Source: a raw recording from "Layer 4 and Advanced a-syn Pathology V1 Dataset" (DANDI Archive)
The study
Alpha-synuclein preformed fibrils, which seed Lewy-like aggregates, were injected into mouse primary visual cortex (V1). Neuronal calcium was imaged there in vivo, in layer 4 at 3-6 months and, in Thy1-jRGECO1a mice, at a later stage (11-13 months).

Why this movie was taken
One of many runs collected to follow V1 activity; this is a visual stimulation run (labelled DG, read as drifting gratings) 12 months after injection. Stimulus times are not stored, and the file does not say whether this mouse got fibrils or was a control. Two-photon imaging of jRGECO1a, a red calcium indicator in excitatory neurons that brightens when they fire; it does not label aggregates. Left: fluorescence, fixed contrast. Right: same field, dF/F above each pixel's 30th percentile in this clip, 0% (black) to +34% (white); fine speckle is noise, embossed edges are tissue motion. 150 frames, 0.4 s apart, 0-59.6 s, from raw frames 875-1474 of 1500 (10 Hz), 4 averaged per frame, rigidly aligned (shifts up to 2 px) and smoothed in time and space, so brief or small events are blunted. No bleaching correction is stated. Scale not recorded; the picture may be rotated or mirrored.

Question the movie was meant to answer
During a visual stimulation run, does fluorescence rise above baseline anywhere in this V1 field, and if so where, when and for how long?

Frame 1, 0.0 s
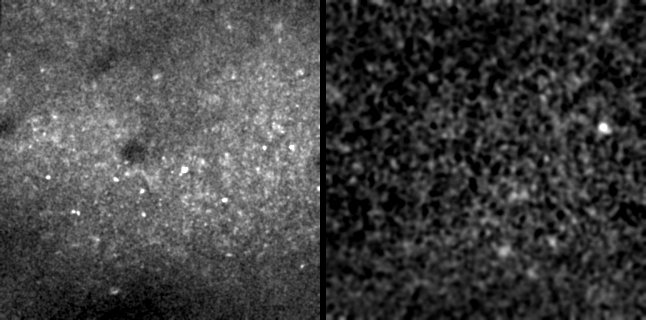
These are excitatory neurons of mouse V1, carrying jRGECO1a in their cell bodies and in the felt of dendrites and axons between them. When a neuron fires, calcium enters through voltage-gated channels, binds the indicator and brightens it; pumps and buffers then clear the calcium over some hundreds of milliseconds or longer. In healthy V1, many such cells fire best to a grating drifting in a preferred direction, while local inhibition keeps population firing sparse. Seeded alpha-synuclein could disturb that balance, but this run alone cannot show it, since the mouse's treatment and stimulus times are unknown.

At this moment the neuropil is moderately active, about 5% above its usual low level across the field, although speckle is coarser in this first frame. One compact site is strongly active, reaching the top of the dF/F scale and coinciding with a small bright cluster in the fluorescence image; it is probably a small soma or a piece of dendrite, already above baseline when the clip opens, so its onset is missed. A few fainter patches nearer the dim edge of the tissue barely exceed noise. The diffuse glow is mainly neuropil, and the round dark gap is probably a blood vessel. The steady bright specks give no matching dF/F, so they may be lysosomal indicator deposits, known for jRGECO1a (PMC4846379, PMC6181368), or lipofuscin, rather than firing cells.

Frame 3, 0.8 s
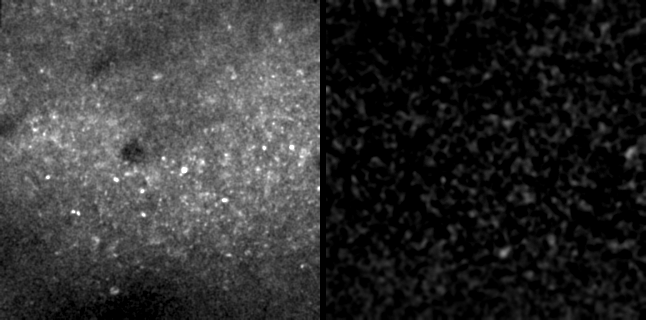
The active site is returning to baseline: its dF/F falls from the top of the scale to about half by 0.4 s and is lost in the noise by 0.8 s, and its small cluster fades from the fluorescence image too. In the V1 of anaesthetized Thy1-jRGECO1a mice the indicator's signal halves in only 0.1-0.2 s after the last response peak (PMC6181368), so this slower fall probably combines tapering firing with temporal smoothing.

The surrounding neuropil drops from about 5% above its low level to that level over the same 0.8 s, so pooled activity in dendrites and axons is probably falling as well. The tissue moves by less than a pixel, which would not readily dim the whole field.

One of the fainter patches near the dim tissue edge stays about 20% above its surroundings, so the fall is not uniform; that cell or process probably still holds raised calcium. Another site, at the margin farther from the vessel, is beginning to rise by 0.8 s. Without stimulus times, none of this can be tied to a grating ending.

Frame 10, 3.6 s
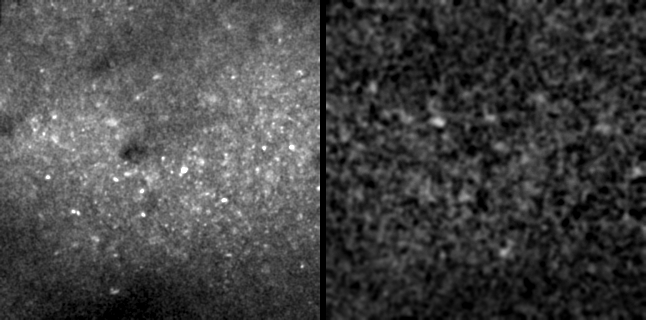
The network is moving out of its quiet phase: after a low at 0.8-1.2 s, the neuropil climbs steadily to about 6% above its low level by 3.6 s. Pooled calcium in dendrites and axons is probably rising, as expected when many inputs become slightly more active, whether from a stimulus or arousal. In other mice, V1 neuropil responds to drifting gratings and varies together over at least 200 µm (PMC5519560).

Against this, compact sites peak at different times. Near the margin farther from the vessel, the site that was rising at 0.8 s peaks at 1.2 s; a stronger one, a rounded body beside the dim tissue, peaks at 1.6 s at about 30% and is gone by 2.4 s. The site that opened the clip becomes active again at 2.4-3.2 s, so it is a cell or process firing in separate bouts, and another in the dim tissue is active with it. A site beside the vessel appears faintly at 3.2 s and is clear by 3.6 s, with a matching cluster brightening in the fluorescence. The patch near the dim edge stays raised by about 20% throughout, far outlasting the other bouts, so it probably spikes repeatedly.

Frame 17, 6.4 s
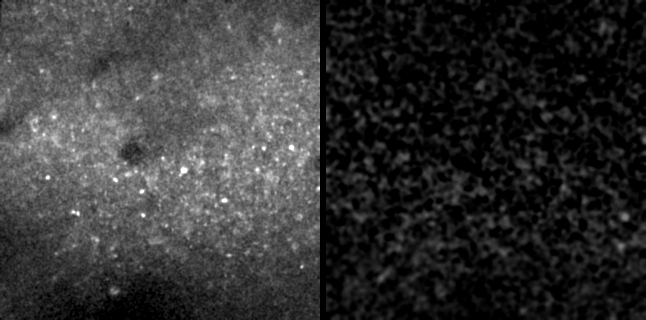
The network passes through its busiest stretch so far, then falls quiet. Neuropil signal holds a plateau near 7% from 4.0 to 5.2 s and drops to about 1% by 6.4 s, so pooled input activity has probably waned.

Compact sites fire in a staggered sequence. As the site beside the vessel fades, a neighbour closer to the vessel peaks at 4.4 s and is gone by 5.6 s; the two may be separate cells or parts of one arbor. A site at the margin nearer the vessel is active from 4.0 to 5.6 s. The long-raised patch finally subsides at 5.2-5.6 s, after more than five seconds. By then two others are bright together: a body in the dim tissue, and the rounded body near the far margin that fired at 1.6 s, now stronger at about 40%. It has repeated after 4 s, so the same neuron is probably being driven again. Both fade by 6.4 s. Such roughly one-second bouts suggest brief spike bursts plus calcium clearance.

The steady specks do not dim in proportion to the neuropil, as they would if illumination fell or blood absorbed more light, so the neuropil drop is more likely a fall in calcium.

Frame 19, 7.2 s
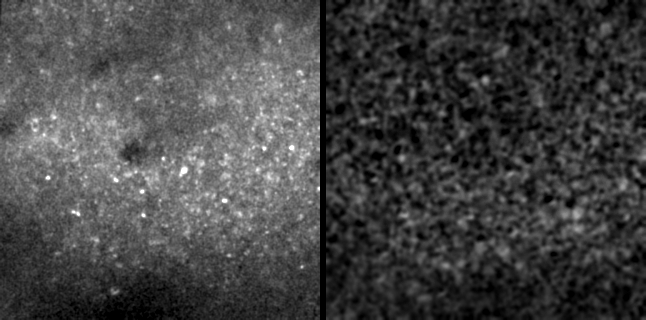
The network is leaving its brief lull. Neuropil dF/F, near baseline at 6.4 s, climbs to about 4% at 6.8 s and 6% by 7.2 s across the whole field, the dim tissue included; it only looks weaker there because the dF/F view damps dim tissue. Many dendrites and axons are probably gaining a little calcium together, as shared visual input or a change in arousal could produce. The tissue's fine structure and position hold steady, so a focal shift is not needed to explain it.

No cell or process fires as strongly as the earlier compact sites. A weak site near the far margin, still visible at 6.8 s, sinks into its surroundings by 7.2 s. The patch that had been raised from the start flickers up again at 6.8-7.2 s, and a weak site appears in the dim tissue at the same time. A small group of patches in the densely labelled tissue rises only modestly above the neuropil. These could be a few weakly active cells or just local neuropil.

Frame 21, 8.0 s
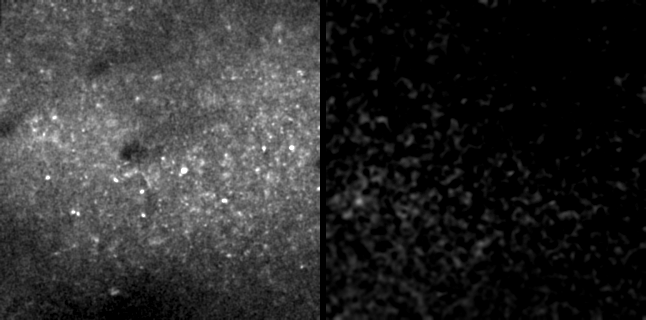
The network's shared neuropil rise ends almost as fast as it began. At 7.6 s the dendrites and axons still hold a modest signal, already thinning above the vessel; by 8.0 s most of the field is at or below its usual low level, with weak signal remaining mainly in the tissue below and to one side of the vessel. Fading synaptic input followed by calcium clearance could produce this. The speed is not a problem, since in anaesthetized Thy1-jRGECO1a mice V1 signals halve in 0.1-0.2 s after the last response peak (PMC6181368). The tissue hardly moves during the drop and the steady specks do not fade in step, so a tilt or focal shift is a weaker explanation; the uneven order may reflect inputs ending at slightly different times across V1.

Local signals do not all follow the decline. A compact site near the far margin stands out faintly at 7.6 s and is gone by 8.0 s, as are the modest patches in the densely labelled tissue. Near the margin closer to the vessel, a small site becomes distinct at 8.0 s, perhaps a weakly firing cell, though it needs to persist to be convincing.

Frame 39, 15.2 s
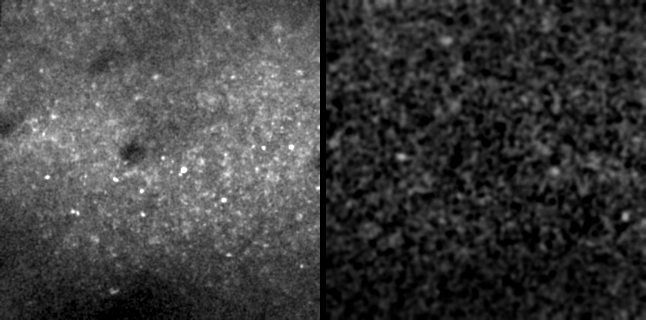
The network drops to a deep quiet at 8.4 s, then shows scattered local activity over a weak, waxing and waning background. The small site that appeared at 8.0 s is gone by 9.2 s, so it remains unconvincing. Three other spots stand out then, the clearest near the far margin, but none persists at 10.4 s.

The strongest event is the rounded body near the far margin, which fires again at 13.2-14.0 s and reaches the top of the scale. Its bouts have now peaked at 1.6, 5.6 and 13.6 s, intervals of 4 and 8 s. Such spacing is what a neuron would show if it answered only some of a regularly paced series of gratings, though chance is still possible. A second body below the vessel, probably a soma, brightens with it at 13.6 s, and a weaker neighbour at the margin is raised around 14.0 s.

A site between the vessel and the margin nearer it behaves differently. It rises by 10.4 s, holds about 30% until 12.0 s and sinks to roughly half that without fully returning to baseline by 15.2 s. Repeated spiking in one soma or process would probably keep calcium raised this long.

Neuropil peaks weakly near 11.2 s, sinks at 12.0 s and rises across the field from 14.0 s, probably through shared input.

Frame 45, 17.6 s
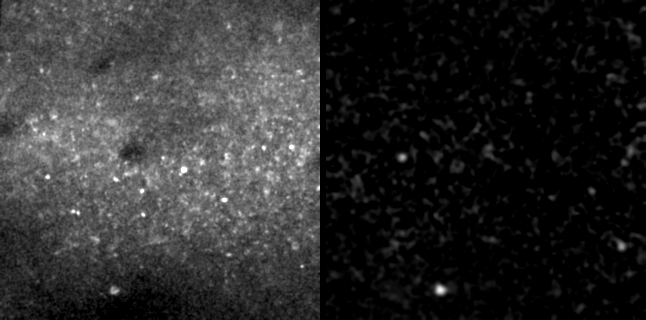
The network's shared activity fades while a few cells or processes stay active. The site between the vessel and the margin nearer it, only modestly raised at 15.2 s, climbs steeply by 15.6 s, stays strong through 16.4 s and declines slowly, remaining visible at 17.6 s. This second bout strengthens the earlier case for repeated spiking there: two seconds of raised calcium probably needs continued firing, not one spike.

Two other sites join as it weakens. The body in the dim tissue becomes clear at 17.2 s and strongest at 17.6 s, above 35%; the rounded body near the far margin rises more weakly with it. The same two were active together at 5.6 s, 12 s earlier, so they probably share a drive, perhaps a recurring grating. The dim-tissue body stays in place and stays visible between bouts, which fits a soma gaining calcium better than a focal shift.

Neuropil wanes gradually from 15.6 s, then drops almost everywhere between 17.2 and 17.6 s. Waning input can explain both phases, because jRGECO1a in these mice can dim within a few tenths of a second, and the tissue's fine structure does not change at the drop.

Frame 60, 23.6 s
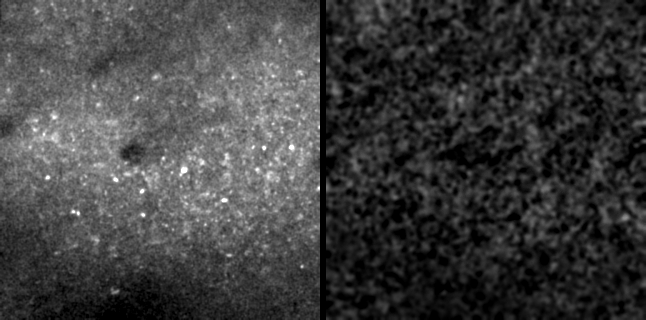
The network swings twice between a deep low and a shared weak rise, while a few cells or processes add brief bouts. The dim-tissue body ends quickly, lost by 18.4 s. By then nearly the whole field is below threshold, yet the site between the vessel and the margin nearer it keeps a trace. It rises again to about 25% at 19.2 s and is gone by 20.8 s, a third bout that supports repeated spiking.

At 19.6 s three other compact sites are active with it: a close neighbour, one just below the vessel and one near the far margin. Shared drive or chance overlap could explain this. At 20.4 s the site on the vessel's edge that peaked at 4.4 s brightens again. The far-margin site that first fired at 1.2 s stands out at 20.8 s and is lost by 21.6 s, so it too is a repeating cell.

The neuropil falls away again at 22.0-22.4 s, then rises almost everywhere by 23.6 s without any convincing compact site. Crests near 15.6, 19.2 and 23.6 s and lows at 18.4 and 22.4 s are each about 4 s apart, as regularly repeated stimulation could produce. The steady specks barely share these swings, which argues against a change in illumination or blood absorption.

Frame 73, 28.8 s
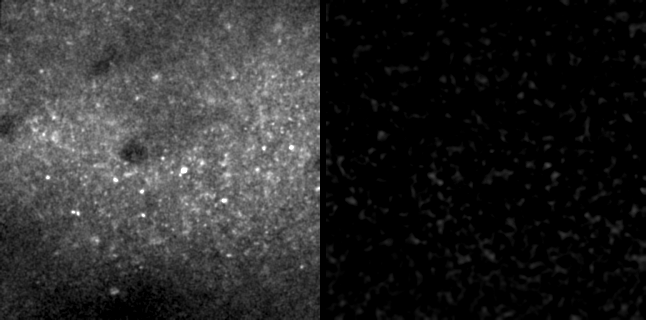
A few neurons fire in near-synchrony, after which the network holds only a weak shared signal that then collapses. A site just below the vessel is active at 24.4 s and gone by 25.2 s. By then three others are bright: two near the far margin and a weaker one in the tissue below the vessel. Each matches a rounded body brightening in the fluorescence, so these are probably somata or thick dendrites admitting calcium during spike bursts.

All three have fired before. The strongest, beside the dim tissue, peaks above 50% at 25.6 s, 12 s after its bout at 13.6 s, when the body below the vessel was also active with it. Its bouts at 1.6, 5.6, 13.6, 17.6 and 25.6 s all fall on one 4 s beat. This makes chance overlap unlikely and a shared, regularly timed visual drive probable, with each cell answering only some presentations. By 26.4 s only the strongest keeps a trace, perhaps from longer firing or slower clearance.

The neuropil does not simply follow them. At 26.0-26.4 s it falls most above the vessel toward the far margin, recovers broadly through 28.0 s without any convincing compact site, and is below its usual low level by 28.8 s. Waning input is the likelier cause, since the vessel and the fine structure look unchanged.

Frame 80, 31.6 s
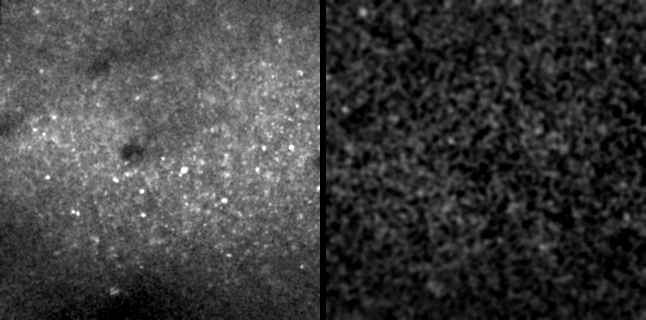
The network falls to its deepest quiet so far, then rises together. After a faint neuropil recovery at 29.6 s, nearly the whole field is at its lowest at 30.4 s and still almost silent at 30.8 s. Dendrites and axons then brighten nearly everywhere by 31.2 s and further by 31.6 s, a swing of about 12% that includes the sparsely labelled dim tissue. A shared volley of visual input or arousal could raise calcium this widely. The crest again comes about 4 s after the previous one, and the tissue neither shifts nor loses fine structure at the low, so focus or overall brightness is a weaker explanation.

Compact activity is sparse. A site beside the marginal dark streak is faint at 30.8 s, before the broad rise, and clearer through 31.6 s; a weaker one lies on the vessel's rim. Tissue movement at these dark edges could mimic both. A spot near the corner above the dark streak at 31.6 s is weak and brief, so it may be a small transient or noise.

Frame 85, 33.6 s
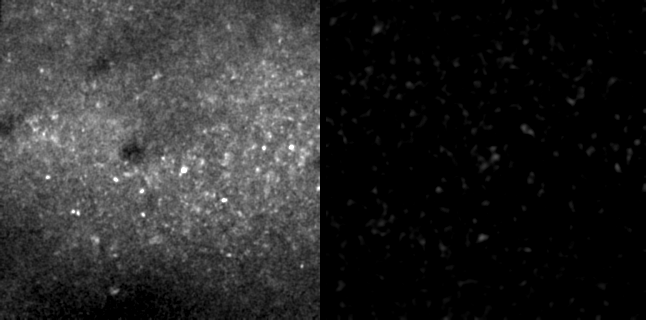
The network's shared rise peaks at 31.6-32.0 s, then drains over about 1.6 s to near silence. Neuropil dF/F falls first in the dim tissue and toward the marginal dark streak, and lingers longest on the opposite side above the vessel. This graded fall fits waning input plus calcium clearance; the tissue does not move measurably meanwhile, which counts against a tilting focal plane, and the last step, by 33.6 s, is not too fast for this indicator.

One probable soma stands out below the vessel, toward the dim tissue. It is active by 32.0 s, distinct through 32.4 s and still slightly raised at 33.6 s against silent neuropil. It matches an oval body larger than the steady specks, the one that fired at 13.6 and 25.2 s. A site at the far margin brightens at 32.8-33.2 s, after the shared peak. It is where the cell active at 1.2, 20.8 and 25.6 s lies, so it is probably that neuron firing again rather than tissue moving against a dark patch. The brief corner spot is gone by 32.0 s.

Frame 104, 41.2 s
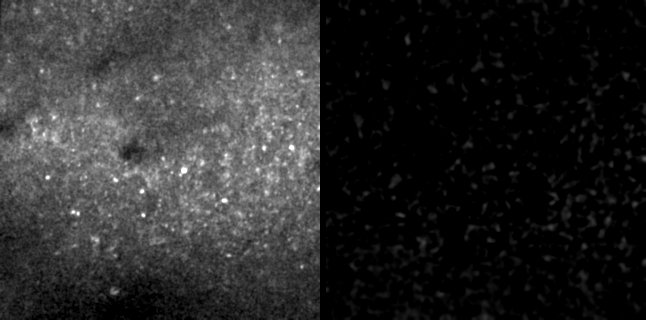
The network falls to its lowest level at 34.0 s, then goes through two more broad, weak rises, while a few cells become active on their own schedule. Neuropil dF/F is up by 35.2 s, very low at 38.0 s, up again around 39.2 s and mostly lost by 41.2 s. These crests keep the roughly 4 s spacing, so repeated visual input is a better explanation than wandering focus or brightness.

At 36.0 s one compact site between the vessel and the far margin becomes strong, matches a brightening spot and is gone by 37.6 s; it was weakly active at 14.4 s. The site between the vessel and the nearer margin fires with it at 36.0-37.2 s, its first clear bout in over 15 s.

At 36.8-37.6 s the rounded body near the far margin and the body in the dim tissue brighten together, as they did at 5.6 and 17.6 s, with the other far-margin cell weakly active. All three bouts of this pair fall on one 4 s beat, which makes a shared stimulus-timed drive probable. They stand out as the neuropil falls silent, which no field-wide brightness change can explain. None remains distinct at 41.2 s. The corner spot of 31.6 s brightens again, more clearly, at 40.4 s, so it is probably a cell or process.

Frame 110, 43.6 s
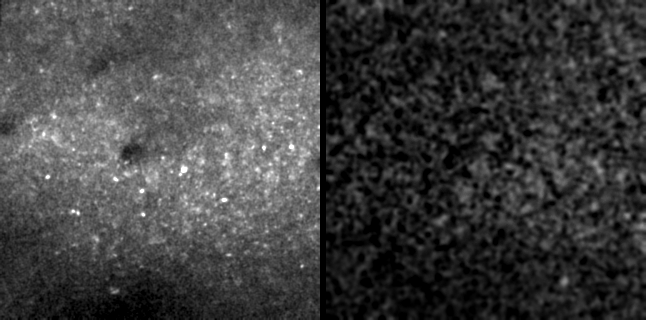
The network stays near silence until 42.4 s, then its dendrites and axons brighten together. By 42.8 s the rise is clearest in the densely labelled tissue between the vessel and the far margin. It strengthens there through 43.2 s and spreads over most of the field by 43.6 s, with the dim tissue lagging. Shared input reaching that neuropil first could produce this order, and a uniform change in brightness explains the uneven start less well. The tissue shifts by only a fraction of a pixel, so a tilting focal plane is possible but unsupported.

Two compact sites stand out. One near the far margin is faint at 42.4 s, distinct at 42.8-43.2 s and then blends into the brightening neuropil, so a cell or process probably became active just before the wider rise. Another, in the dim tissue away from the rounded body seen earlier, emerges at 43.2 s and sharpens by 43.6 s. It has no obvious matching body in the fluorescence, but the same spot was weakly raised at 14.4 s, which makes a real cell or process somewhat more likely.

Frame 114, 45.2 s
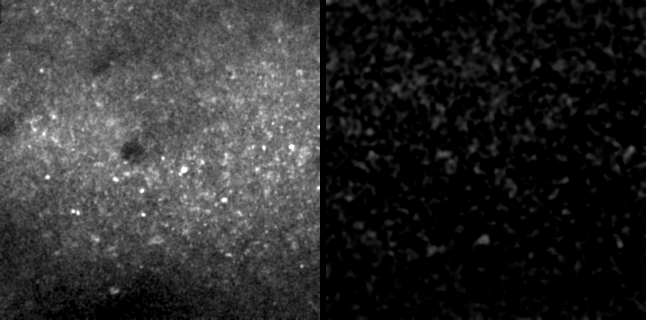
The network's shared rise crests at 44.0-44.4 s and collapses by 45.2 s. The densely labelled tissue that brightened first also loses signal early, while weak neuropil activity lingers longest above the vessel. That order could reflect input waning at different times across V1, followed by calcium clearance. The vessel keeps its usual contrast and outline at this low, so nothing points to a change in focus or blood absorption.

One probable soma outlasts the neuropil. The oval body below the vessel, toward the dim tissue, is raised by 44.4 s and remains so at 45.2 s; it is probably the cell active at 13.6, 25.2 and 32.0 s, firing again. The rounded body near the far margin, its partner at 13.6 and 25.6 s, is weakly raised with it at 45.2 s. A compact site nearer the vessel is distinct at 44.4-44.8 s and gone by 45.2 s; it also fired at 24.4 s. The dim-tissue site from 43.6 s is barely visible by 44.0 s, then lost. The far-margin site beside a steady speck, faint at 44.8-45.2 s, lies where a repeating cell does, so it may be a weak bout rather than tissue movement.

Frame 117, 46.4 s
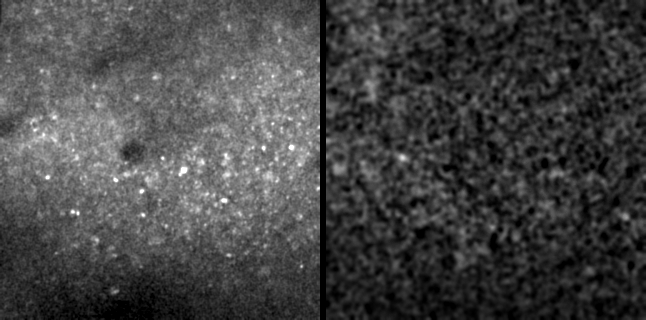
The network touches near silence again at 45.6 s, then its dendrites and axons gain signal almost everywhere by 46.0 s and reach about 6% by 46.4 s. The rise is somewhat stronger on the vessel's side of the field, toward the nearer lateral margin, but it includes the dim tissue. A shared volley of input or a change in arousal could raise neuropil calcium this quickly and widely. It comes only about 2 s after the previous crest, so it breaks the 4 s spacing and may be a spontaneous or arousal-related event. The tissue's fine structure is stable over these frames, so a focal shift is not needed.

The oval body below the vessel is still raised at 45.6 s but lost by 46.0 s, ending its bout just before the neuropil rises. The rounded body near the far margin fades over the same step. The site between the vessel and the nearer margin appears at 46.0 s and strengthens to about 20% by 46.4 s, the same cell or process that fired for long stretches between 10 and 20 s and again near 36.8 s. Two hazier patches nearer that margin also grow, perhaps local clusters of active neuropil.

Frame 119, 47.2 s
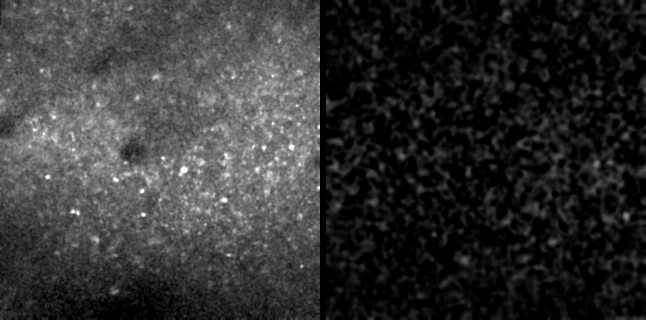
The network's shared rise ends quickly. Dendrites and axons lose only a little signal by 46.8 s, then fall to near baseline across most of the field by 47.2 s, with faint neuropil activity lingering in the densely labelled tissue toward the far margin. Waning input followed by calcium clearance can account for this; the last step, which includes the dim tissue, is within the indicator's decay speed, and neither the vessel nor the specks change enough to show a focal shift.

The compact site between the vessel and the nearer margin peaks at 46.4 s, is slightly weaker at 46.8 s and leaves only a trace by 47.2 s. A bout of about one second fits a brief spike burst in a small soma or process, much shorter than this site's earlier bouts. The hazy patches nearer that margin fade with the neuropil, as local neuropil activity would. A small spot near the far margin stays weakly raised throughout, perhaps a weakly active process.

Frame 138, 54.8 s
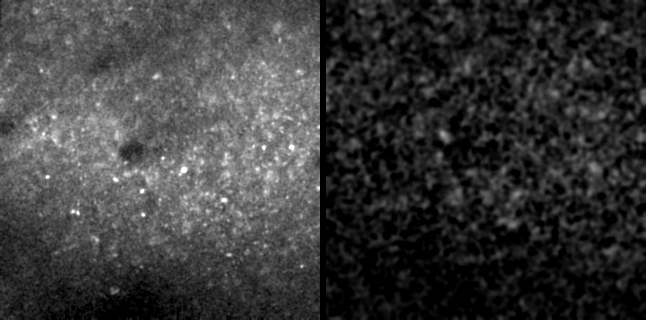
The network swings between a broad weak rise and near silence while a few cells or processes fire in turn. Neuropil dF/F is raised across the field at 48.4 s, falls away at 49.6 s to a deep low at 50.0-50.4 s, and is up again at 51.2-54.8 s with only shallow dips. Shared input could drive this, and the steady specks do not share the depth of the low.

The strongest site, between the vessel and the far margin, peaks above 25% at 48.4 s and is gone by 49.6 s, so it was probably a brief spike burst; it is the cell that fired at 36.0 s, 12 s earlier. The two far-margin cells then brighten together at 49.6 s against fading neuropil, as they did at 25.6 s and, weakly, at 37.6 s, again 12 s apart. These repeats support a regularly timed drive reaching particular cells. Around 50.8-51.2 s, several spots near the vessel are active together, perhaps co-driven cells or parts of one arbor.

The site on the vessel's edge that fired at 4.4 and 20.4 s is bright at 53.2-53.6 s and weaker at 54.8 s. It matches a small bright body, so it is probably a soma or process firing again; the vessel's outline is steady enough that movement is unlikely.

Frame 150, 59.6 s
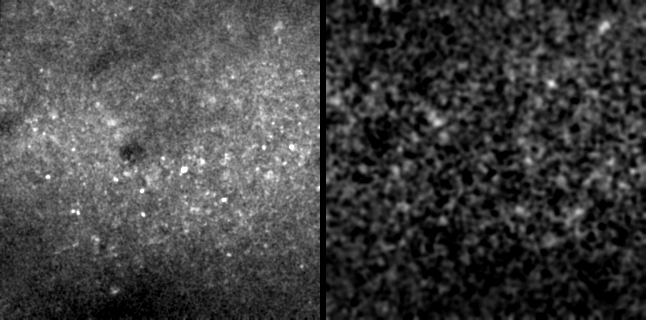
One neuron now holds raised calcium longer than most sites in this clip. In the corner beyond the densely labelled tissue, on the far side from the vessel, a rounded body, probably a soma or thick dendrite, rises gradually, is faintly active at 55.6 s, clear by 56.4 s and still raised when the clip ends. It stays bright at 57.2 s while the neuropil is near silent, so a field-wide brightness change cannot explain it. More than three seconds of signal probably needs repeated spiking. It is not the corner spot of 31.6 and 40.4 s, which lies in a different corner, and it was not clearly active before.

Other sites are briefer. The one bright at 57.2 s is the repeating site between the vessel and the nearer margin, last active at 46.4 s. At 58.0 s two sites between the vessel and the far margin are bright, with another below the vessel; these are soon gone. A small body beside the vessel is raised from 58.0 s on; it is the one that was active at 3.6 s.

Neuropil crests near 56.0 s, dips to baseline at 57.2 s and recovers. The coarser speckle at 59.6 s probably reflects less smoothing at the clip's end, so new spots there are unreliable.

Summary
In V1, excitatory neurons admit calcium when they spike. jRGECO1a reports that calcium in somata and in the neuropil, their mesh of dendrites and axons, then dims as calcium is cleared. Here a sparse set of cells fired in bouts, mostly lasting about one to two seconds, and several fired repeatedly. The most active, a rounded body near the margin farther from the vessel, peaked at 1.6, 5.6, 13.6, 17.6, 25.6, 37.2 and 49.6 s, and weakly at 45.6 s, always at the same point of a 4 s cycle. A second far-margin cell shared many of these bouts, a body in the dim tissue joined at 5.6, 17.6 and 37.2 s, and a soma below the vessel at 13.6, 25.2 and 45.2 s. Others kept their own timing: a site between the vessel and the nearer margin stayed active for much of 10.4-20.0 s and fired again near 36.8, 46.4 and 57.2 s; one patch was raised from 0.0 to about 5 s, and a corner body from 55.6 s to the end.

The neuropil rose and fell across the field by about 10-15%, with the highest crests near 4.0, 44.0, 46.4 and 56.0 s and the deepest lows near 8.4, 18.4, 22.4, 30.4, 34.0, 38.0 and 50.0 s. Many crests were also about 4 s apart. The steady specks shared only about a quarter of this swing or less and the tissue moved less than a pixel, so shared input is likelier than illumination, blood absorption or focus.

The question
The movie answers it largely. Fluorescence rises above baseline at compact sites scattered across the field, reaching about 20-60%, usually for one to two seconds and sometimes five or more. Bright bodies match the best cases, and nearly all outlying local changes were rises, not dips, so they are not noise. Broad, weaker rises occur in the neuropil. The 4 s timing is probably the grating schedule: local signals rhythmic at exactly this interval also occur in three of four other grating runs from this study but hardly in a spontaneous run, and in another run of this mouse they fall at a similar point of the cycle counted from the start of recording. Which grating drove which bout stays unknown without stimulus times, and without treatment information nothing here bears on alpha-synuclein pathology. Smoothing blurs onsets and hides small events.

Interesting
First, a few cells keep the same 4 s beat but skip many beats, several times returning after 12 s. They probably prefer particular gratings in a repeating sequence. I am confident of the timing and that the same bodies return, less so of tuning. Stimulus logs and traces from fixed cell outlines, compared with a blank-screen run in this mouse, would test this.

Second, local bouts and neuropil swings are often dissociated: the corner body stays bright at 57.2 s while neuropil is near silent, and the most active cell's trace does not follow the field. Other work finds V1 neuropil responsive to gratings and coherent over at least 200 µm, far more than cells are (PMC5519560), which fits. Pupil and running records, plus a calcium-insensitive second fluorophore, would separate stimulus, arousal and optical causes.

Third, many bright specks persist from 0.0 to 59.6 s without matching dF/F. They may be lysosomal indicator, known in these mice (PMC6181368), or lipofuscin. Their steadiness is clear and their identity is a guess. Emission spectra, unlabelled littermates and LAMP1 staining would distinguish these.

